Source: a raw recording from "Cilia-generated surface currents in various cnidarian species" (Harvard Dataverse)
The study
The authors filmed live cnidarians of many groups (corals, anemones, octocorals, hydrozoans, jellyfish and others), usually three specimens per species, after applying concentrated fluorescent beads to trace water movement along the body surface, in a study of surface currents and cilia. No treatments or controls are recorded.

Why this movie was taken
It is one recording of this survey. Aiptasiogeton is a sea anemone, a solitary polyp with tentacles around an oral disc (general knowledge). Colour-camera footage under red fluorescence lighting; bright dots, clumps or defocused discs are beads (63-75 µm; size and lighting inferred from a same-named video). Cilia are not labelled; tissue tints depend on the lighting. It comes from the authors' Imaris file and is probably another take or time segment than the deposited videos. Bead application time and animal orientation are unknown. Frames are 0.1333 s apart, 0 to 44.3 s (listed rate, unverified), one in 2 kept; about 16 µm/pixel (inferred). Beads can also move by sinking, leftover flow or the animal's own movements, and can stick in mucus; whole-view shifts and focus or brightness changes can come from the camera or operator. A round black border is the edge of the optics.

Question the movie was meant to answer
Do beads move along the animal's surface, and if so where, in which direction and how consistently?

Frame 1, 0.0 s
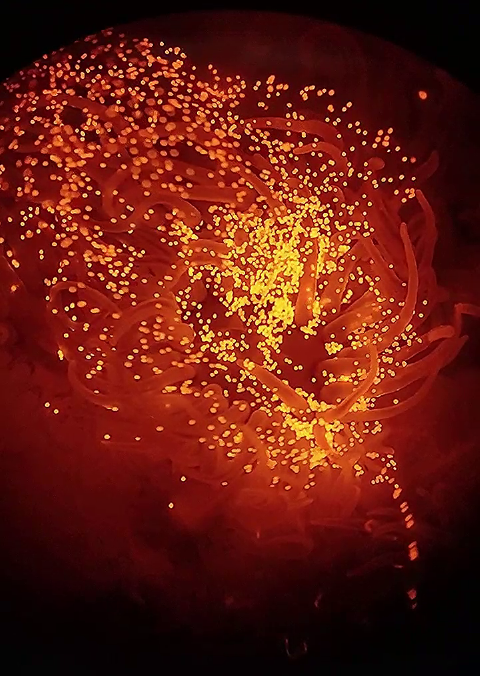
The animal is a solitary sea anemone, a polyp with a crown of hollow, muscular tentacles around an oral disc and a central slit-like mouth. In anemones generally, the outer epithelium carries cilia, mucus-secreting cells and stinging cells. Ciliary beating can move particles across the disc and along the tentacles, towards the mouth as food or outward as waste. Ciliated grooves in the pharynx (siphonoglyphs) drive water into the gut cavity. The beads test whether such transport occurs here, and whether it has a consistent direction; the cilia themselves are not visible.

The polyp is open, with many slender tentacles extended and gently curved rather than withdrawn, so bead loading has not left it fully contracted. Beads lie densest over the central part of the crown, probably on the oral disc and the tentacle bases, although the mouth is not clearly resolved. A second dense patch lies among tentacles near the margin, and a string of beads trails away beyond it, possibly held in a mucus strand. On the opposite side, many beads look blurred and enlarged, so they sit at another depth and may still be suspended or sinking. This uneven pattern could simply reflect where the beads were released; only their later paths can reveal surface transport.

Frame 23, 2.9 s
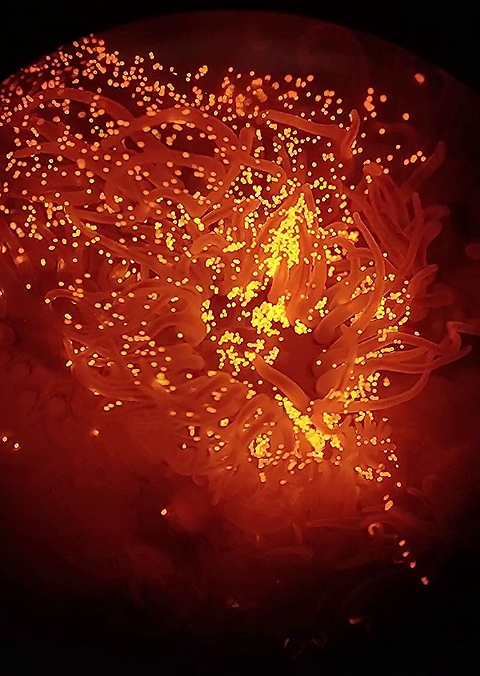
The anemone is collecting beads among its tentacles and on its disc, but gravity and leftover flow probably account for most of this so far. Over the far side of the crown, the suspended cloud thins steadily and many remaining beads sharpen as the tentacles beneath come into view, suggesting that some are sinking between them. The rest share one sideways drift along the far margin, about 0.3 mm/s, as a passing current would produce. Near the centre, scattered beads condense into a wedge between tentacles and separate clumps beside a bare, dark area of probable oral disc. Mucus may be binding these clumps, with cilia or tentacle movement gathering them, but no shared inward or outward path is evident yet.

The tentacles also flex: one on the far side swings and hooks its tip, while others bunch at the side, so muscle contraction is moving beads too. The trailing string slides away from the crown and breaks up, making falling beads likelier than the anchored mucus strand I suggested earlier.

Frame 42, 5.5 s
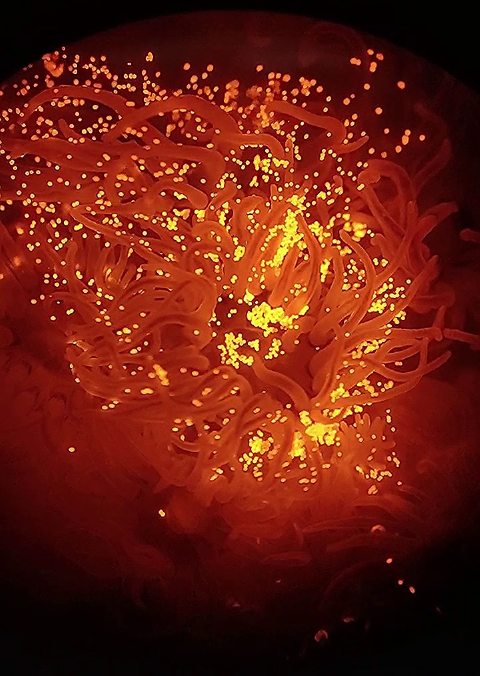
The polyp is actively reshaping its crown while its disc holds on to beads. Tentacles bend and hook over, including a loop on one flank and several on the far side, while short inner ones come into clearer view around the disc. This points to contraction of the tentacles' muscles, probably a response to the beads touching them. Between them, the bead wedge narrows and is partly hidden, and the elongated marginal patch becomes more compact beneath bending tentacles, so muscle may account for much of this regrouping.

On the disc, two clumps stay nearly in place as loose beads around them thin out. They are probably held together by mucus, and show no steady transport toward a mouth.

Outside the crown, the far-side beads do not stream away from the disc. Most slide sideways along the margin together at about 0.2–0.3 mm/s, slightly slower than before, and only those at one flank move outward. The trailing string moves away from the crown at about 0.2 mm/s. A shared drift that ignores the animal's radial plan fits water left moving by the release better than cilia.

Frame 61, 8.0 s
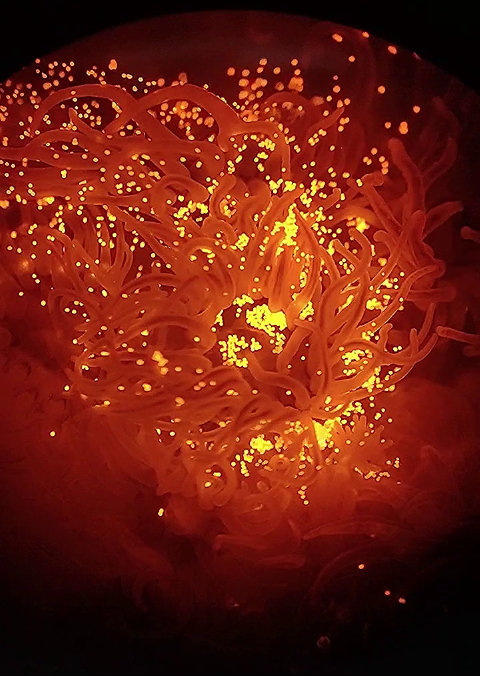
The anemone keeps working its tentacles, and the beads are now parting into a retained fraction and a drifting one. Near the disc, loose beads between tentacle bases on the far side close up into short chains and clusters, while the larger of the two disc clumps becomes more compact and the smaller barely moves. Mucus probably makes the beads cohere, with tentacle bending or weak ciliary currents pressing them together, but no stream of beads connects the clumps to a recognisable mouth.

The tentacles do not move in unison: a hooked one on one flank straightens outward, an arching one on the far side curls its tip down, and others fold over trapped beads. This favours local muscle responses over a coordinated withdrawal or feeding bend.

Beyond the crown, far-side beads still drift mainly sideways along the margin, mostly at 0.1–0.25 mm/s and slowing, with outward movement only at one flank. The trailing beads also slide partly sideways, while another near the column stays put. This fading shared motion points to leftover flow and sinking, although cilia could contribute.

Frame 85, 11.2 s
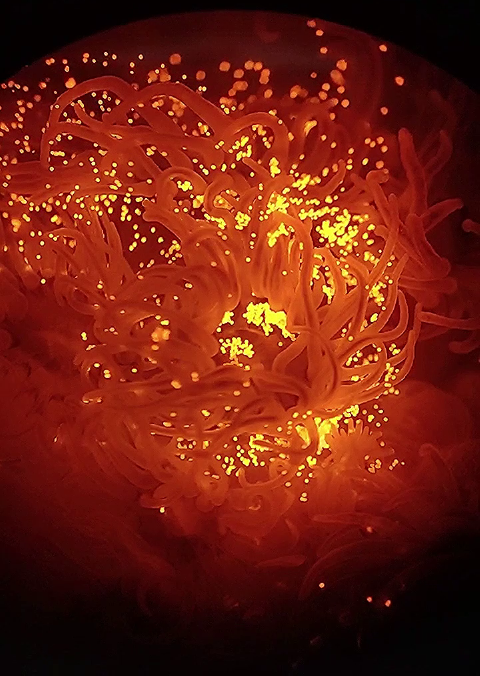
The polyp's tentacles now look like the main force moving the beads near its disc. Beside the disc, on the far side, tentacles standing over the central bead wedge bend across it, while loose beads just behind them close into a dense new patch within about a second, around 9.3–10.1 s. This burst coincides with the bending, so tentacle muscle probably pushes beads together, or uncovers some already there; a steady ciliary current would be expected to act more gradually.

Farther out, the arching tentacle curls its tip inward as beads within its bend gather into a cluster, another sign of local contraction, perhaps aided by sticky mucus. The marginal patch instead breaks up and is partly covered by a bending tentacle, so its earlier compaction was not lasting collection.

The two disc clumps remain in place, the smaller tightening, with no visible passage into a mouth. Trailing beads drift sideways in the same direction but at unequal speeds, about 0.07–0.2 mm/s, consistent with sheared water around the animal.

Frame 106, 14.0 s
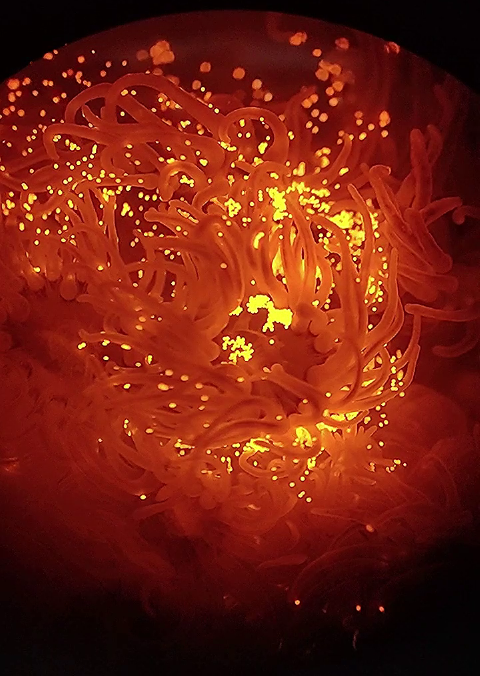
The anemone is drawing tentacles back from one side of its oral disc, uncovering it. Those tentacles curl or shorten between about 11.7 and 13.6 s, leaving rounded bases or tips around a largely bare surface, probably by contracting their longitudinal muscles. The exposed disc shows no bead stream and no clear mouth. The larger clump tightens and shifts slightly toward the far side, while the smaller holds its place. Mucus binding with a gentle tug from the disc or tentacles fits this better than steady ciliary transport.

On the far side, loose beads gather into a compact rosette by about 12.1 s and stay together as neighbouring tentacles move, which strengthens the case for sticky mucus. The arching tentacle closes into a ring, but fewer beads now lie inside it, so curling does not reliably retain them.

Trailing beads still drift the same way at unequal speeds, roughly 0.06–0.2 mm/s, consistent with sheared water.

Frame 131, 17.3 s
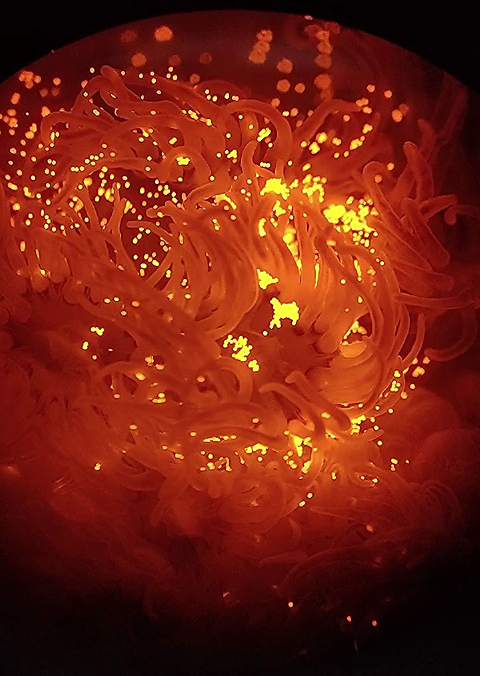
The anemone's larger mucus-bound clump now divides, giving the clearest directed movement on its disc so far. One lobe, joined at first by a neck of beads, separates around 16 s and travels as a unit toward the far-side tentacle bases, about 0.5 mm in all, speeding up to roughly 0.2 mm/s, while the remainder shifts only slightly. Meanwhile a small cluster of about six beads comes into view beside a short tentacle tip at the disc's near edge around 14.5 s. It crosses about 0.3 mm of disc at 0.12 mm/s and stops beside the smaller clump, which itself stays put.

Both loads head toward the far side, so one moves outward while the other moves toward the disc's middle. A one-way ciliary sweep could do this, as could beads sliding down a tilted disc or bending tentacles tugging sticky mucus; tall tentacles beside the disc fold over from about 14.5 s.

Beyond one flank, a second bare disc with its own radial furrows and tentacle bases is exposed, so a neighbouring polyp probably shares the view. On the far side, patches become denser as tentacles crowd them, the rosette loosens, and the arching tentacle reopens its ring, showing that its curl is reversible. Trailing beads slow to about 0.05–0.1 mm/s, as fading leftover flow would predict.

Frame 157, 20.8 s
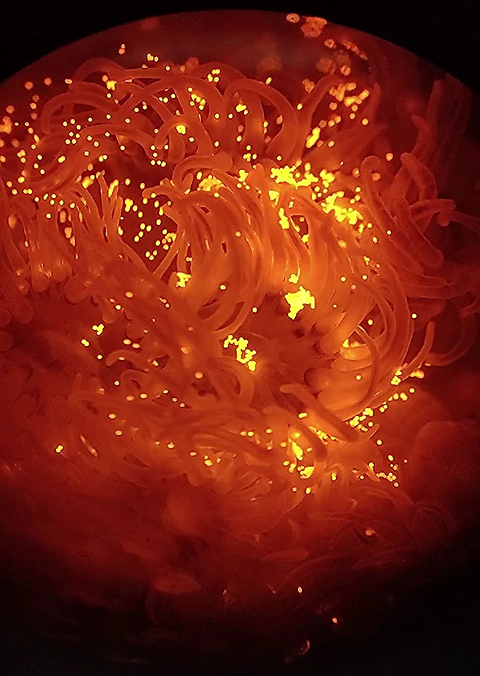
The anemone's larger mucus-bound clump is now moving on its own, part of the steadiest transport seen so far. It creeps about 0.3 mm toward the far-side tentacle bases at nearly 0.1 mm/s, without an obvious jerk, and a small lobe begins to push out ahead of it. The detached lobe continues in a similar outward direction, though not parallel, then narrows and disappears among overlapping tentacles by about 20.3 s. A lone bead near the disc's middle also travels toward the far side, quickening from about 0.1 to 0.2 mm/s; with no clump around it, it is harder to explain by a tentacle tugging mucus. Outward clearance by disc cilia and mucus is therefore more plausible. However, the smaller clump stays nearly in place while opening into a looser ring, so transport is local at most, and disc muscle or a sloping disc could also contribute.

On the far side, an upright tentacle folds over from about 18.5 s, and the beads beneath its bend become a compact patch, probably gathered by muscle and held by mucus. Another cluster appears between nearby tentacle bases, perhaps partly uncovered. Most trailing beads have nearly stopped, so the leftover flow on that side has largely died away.

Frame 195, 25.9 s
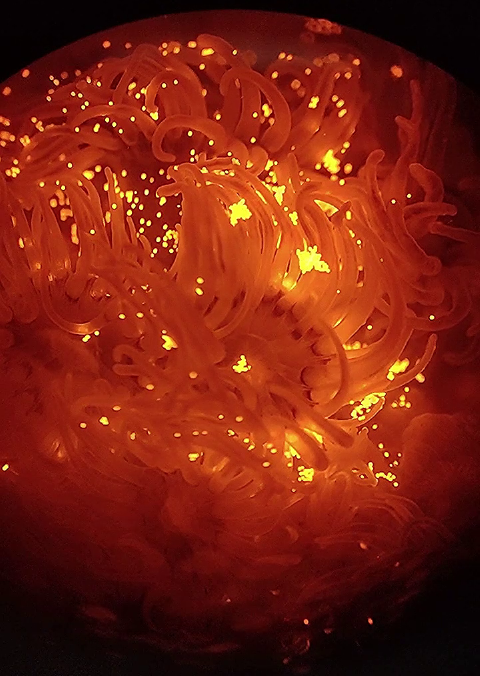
The anemone is now carrying several bead clumps outward at once, and transport has probably passed from the disc onto the tentacles. The larger clump moves about 0.7 mm at 0.1–0.17 mm/s, crossing the tentacle bases, while a small lobe it sheds runs ahead along the tentacles at about 0.2 mm/s. A second compact clump emerges from about 21.6 s on the path of the lobe that vanished, so is probably the same load, and creeps toward the tips at roughly 0.1 mm/s.

Around 22.9 s the smaller disc clump splits too. About half its beads slide roughly 0.25 mm to the disc's rim and pass beneath tentacles by 24.7 s. Those left behind, near the disc's middle, narrow to slivers beside a diffuse glow, then reappear as a compact clump by about 25 s. They may have dipped into a fold, perhaps the lips of the mouth; the mouth is not resolved, so swallowing of a few beads can be neither shown nor excluded.

Repeated outward travel strengthens the case for mucus-bound clearance by cilia, with tipward beating on the tentacles as reported in some other anemones; slow bending could still contribute. Beside the crown's bare gap, another cluster moves at about 0.3 mm/s until 23.4 s, then stalls and loosens. Dense far-side patches are largely covered by folding tentacles.

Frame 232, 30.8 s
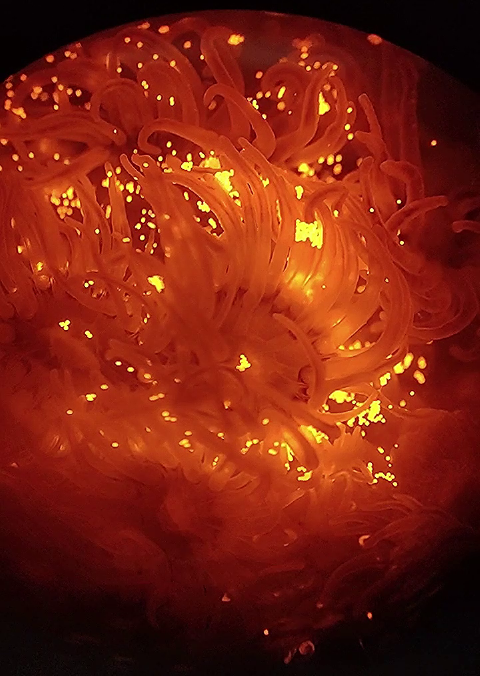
The anemone is now clearing beads toward the tentacle tips along several neighbouring routes, the strongest case yet for surface transport. Beads on the tentacle curtain beside the bare gap move tipward at about 0.3–0.4 mm/s, and a second group follows much the same path from about 27.5 to 29.2 s. Behind them, where this crown meets its neighbour's, a clump leaves the tangle of tentacles and travels about 1 mm toward the gap, speeding up from roughly 0.15 to 0.3 mm/s. Successive loads on one route fit tipward cilia carrying mucus better than a single tentacle's tug, although the curtain is also bending.

The larger clump slows to about 0.07 mm/s after 27 s, perhaps snagged among tentacles, while the second reaches the tentacles' outer ends and stretches out, partly covered. The smaller disc clump barely moves, which rules out a whole-view shift and shows that transport is still uneven.

Elsewhere, tentacles close over the gap and hide loose beads, while a rosette appears nearby around 29 s, either gathered or uncovered by their movement.

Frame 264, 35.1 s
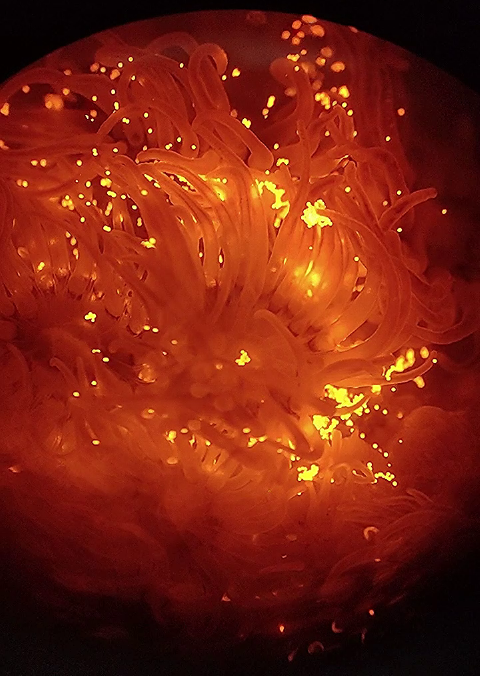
The anemone keeps exporting mucus-bound loads toward its tentacle tips, slowly and unevenly. The larger clump keeps up its weak outward creep at about 0.07 mm/s, no faster than before, so it is being dragged or only partly held rather than stuck fast. It frays at the edges from about 33.6 s, as if its mucus were loosening. Beside the gap, another clump travels about 0.6 mm in the same tipward direction at roughly 0.15 mm/s, half its earlier best speed. Beads on the curtain there slide tipward at about 0.2–0.3 mm/s before tentacles close over them. Similar directions at different speeds fit tipward cilia, with tentacle bending added on top.

Muscle still handles other beads. The second clump flattens and is mostly covered by folding tentacles, while an elongated cluster emerges beside it around 33 s, probably uncovered. The rosette thins out, so it was not stable retention. Marginal beads regroup into denser clusters as a nearby tentacle straightens outward.

The smaller disc clump still barely moves, and no beads visibly enter a mouth. On the far side, blurred beads drift beyond the crown, possibly shed from it or simply carried by water.

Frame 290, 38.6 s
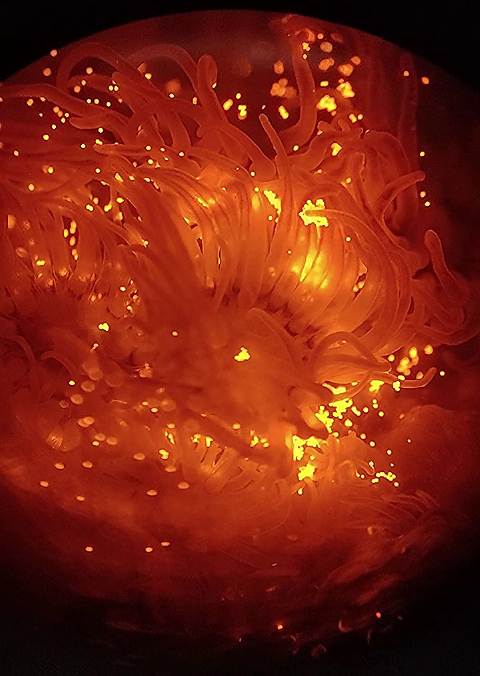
The anemone's mucus-bound export has largely stalled, and the clearest bead movement is now in the water. The larger clump stays almost in place beneath a slender tentacle. Either tentacles are holding it, or ciliary transport is too weak to move it. The small disc clump hardly moves.

On the neighbouring polyp's disc, ringed by its own tentacle bases, a cluster of a few beads creeps about 0.3 mm at 0.08 mm/s. It moves from beside a raised ridge, probably that polyp's mouth, toward the rim facing the first polyp. That is outward for the polyp carrying it, the same sense as the earlier clearance on the first disc, and no tentacle visibly touches it.

Meanwhile, blurred beads spread from above the disc's near edge across the near side of the crown. Some sharpen and pass beyond it at about 0.3–0.7 mm/s. Sinking or a passing water current explains this better than surface cilia; their source is not visible.

Far-side tentacles uncurl and extend, probably as their muscles relax. Near the margin, a tentacle lifts aside and a dense bead patch appears beneath it, more likely uncovered than newly collected.

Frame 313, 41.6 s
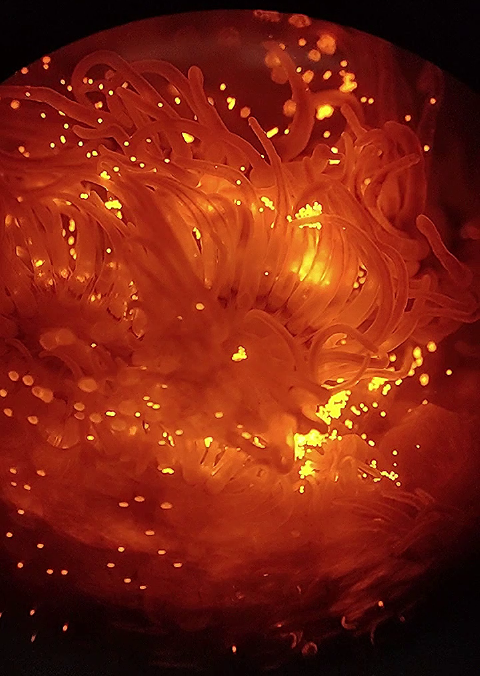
The anemone's surface transport stays weak while suspended beads stream past its near side and off the crown. Large, blurred beads appear above the near-side tentacles, sharpen as they move outward and pass the body margin, so they are probably sinking from the water above. Most cover about 0.3–0.8 mm/s and the fastest about 1 mm/s, quicker than nearly all the mucus-bound loads. Their broadly parallel paths suggest sinking in a shared flow, whose origin is not visible. Cilia may contribute close to the epithelium, but these paths do not show it.

The small disc clump barely moves, and the larger one shifts only slightly. On the neighbouring disc, the bead cluster creeps another 0.3 mm at about 0.14 mm/s and reaches the tentacle bases at the rim, where tentacles obscure it around 41 s. It is thus leaving that disc outward while the flow overhead runs another way, so suspended water movement does not explain it, and surface transport probably continues there.

Muscle remains active: a far-side tentacle bends sideways, another curls into a ring, and a compact cluster appears between tentacles near the gap, either gathered or uncovered.

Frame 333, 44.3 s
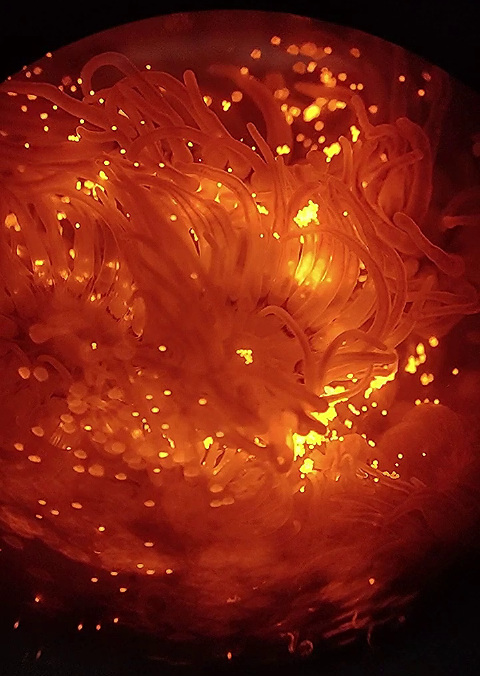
The anemone ends the recording with two differently directed bead motions on its near side, best explained by separate processes. Blurred beads, now more numerous above the near-side tentacles, move outward past the body, mostly at 0.3–0.8 mm/s. Groups keep their spacing as they go, as expected of beads sinking in a shared flow. Beneath them, a sharp bead pair among the near-side tentacles creeps at about 0.13 mm/s across and against that stream, toward the neighbouring polyp rather than toward the nearer disc's middle, and a few neighbours follow more slowly while adjacent beads stay fixed. Surface cilia could drive this creep, but slow tentacle bending could too; the bases and tips of these tentacles are not clear enough to call it inward or tipward.

The small disc clump loosens and shifts only about 0.1 mm, and the larger one stays put. Tentacles fold over the beads beside the gap, and a far-side tentacle withdraws as more beads sharpen beyond the crown.

Overall, surface transport looks likely but local and intermittent. The loads that could be followed best moved outward from a disc or along tentacles, and no ingestion was clearly visible.

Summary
The anemone sorts the beads with three processes: muscular tentacles push and cover them, mucus probably binds them, and surface cilia probably carry some bound clumps outward. At 0 s beads lie scattered over an open crown, and far-side beads in the water share a sideways drift that slows from about 0.3 to 0.15 mm/s by 11 s, as leftover flow would. By 8 s loose beads have thinned and two clumps remain on the disc. From about 9 to 14 s tentacles bend and draw back, crowding beads and uncovering bare disc.

Around 16 s the larger clump splits. Its remainder creeps from the disc across the tentacle bases at about 0.1–0.17 mm/s, mainly at 17–27 s. Around 23 s the smaller clump also splits: half slides to the disc's rim and half stays near the middle. Other loads move tipward until about 35 s. Transport then weakens, and from about 36 s suspended beads stream past the near side, probably sinking in a shared flow.

More than one polyp is in view: beside the main disc lies a second, with its own furrows, tentacle bases and raised ridge.

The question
The movie answers this partly. Bead clumps do move along the surface, most convincingly outward from the disc over the tentacle bases and toward the tips. The larger clump's change of position between 14.0, 20.8 and 30.8 s shows this, while beads left near the disc's middle rule out a whole-view shift. Between 25.9 and 30.8 s, successive beads take similar tipward routes at 0.3–0.4 mm/s. On the second disc a cluster also moves outward, reaching the rim by about 41 s. Other recordings of this species fit: in specimens 1 and 2, bead clumps leave the disc in pieces over the tentacle bases.

Direction is fairly consistent, but timing is not. One small cluster crosses from the near edge to the disc's middle at 14.5–17.5 s, the larger clump stalls by 38.6 s, and near-side beads creep sideways at 44.3 s. On the main disc, all followed loads head toward the far side, so a tilted disc could add to the motion, and tentacle bending often coincides with it. Cilia are known on the tentacles and mouth edge of related black corals [PMC13319206]; here they are plausible drivers, not demonstrated.

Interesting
1. *Beads that stay in the middle.* After half the smaller clump leaves, the rest narrows to slivers beside a diffuse glow (about 22–24 s), re-forms, and stays near the disc's middle to 44 s. In specimens 1 and 2 a few beads likewise remain beside a pale central ridge, probably the mouth, as the disc around them clears. Flow may be weakest there, or mouth lips may grip beads, with a few possibly swallowed. I am confident of the contrast, not the cause. Focused close-ups, bead counts and a gut check would test it.

2. *Neighbouring polyps.* The second disc (clearest at 17.3–40 s) shows that beads may pass between crowns, so "inward" for one can be "outward" for the other. Confidence is high that there is a second disc, low on whether it is a separate animal or one dividing. Views from above and below under white light would settle it.

3. *Local tentacle responses.* Single tentacles curl, hook and reopen independently (8–17 s), perhaps reacting to bead contact or moving spontaneously. Confidence is high for the independence, low for the trigger. Filming before bead release, touching single tentacles, and relaxing the muscle with magnesium while checking that cilia still beat would test this and separate muscular from ciliary transport.

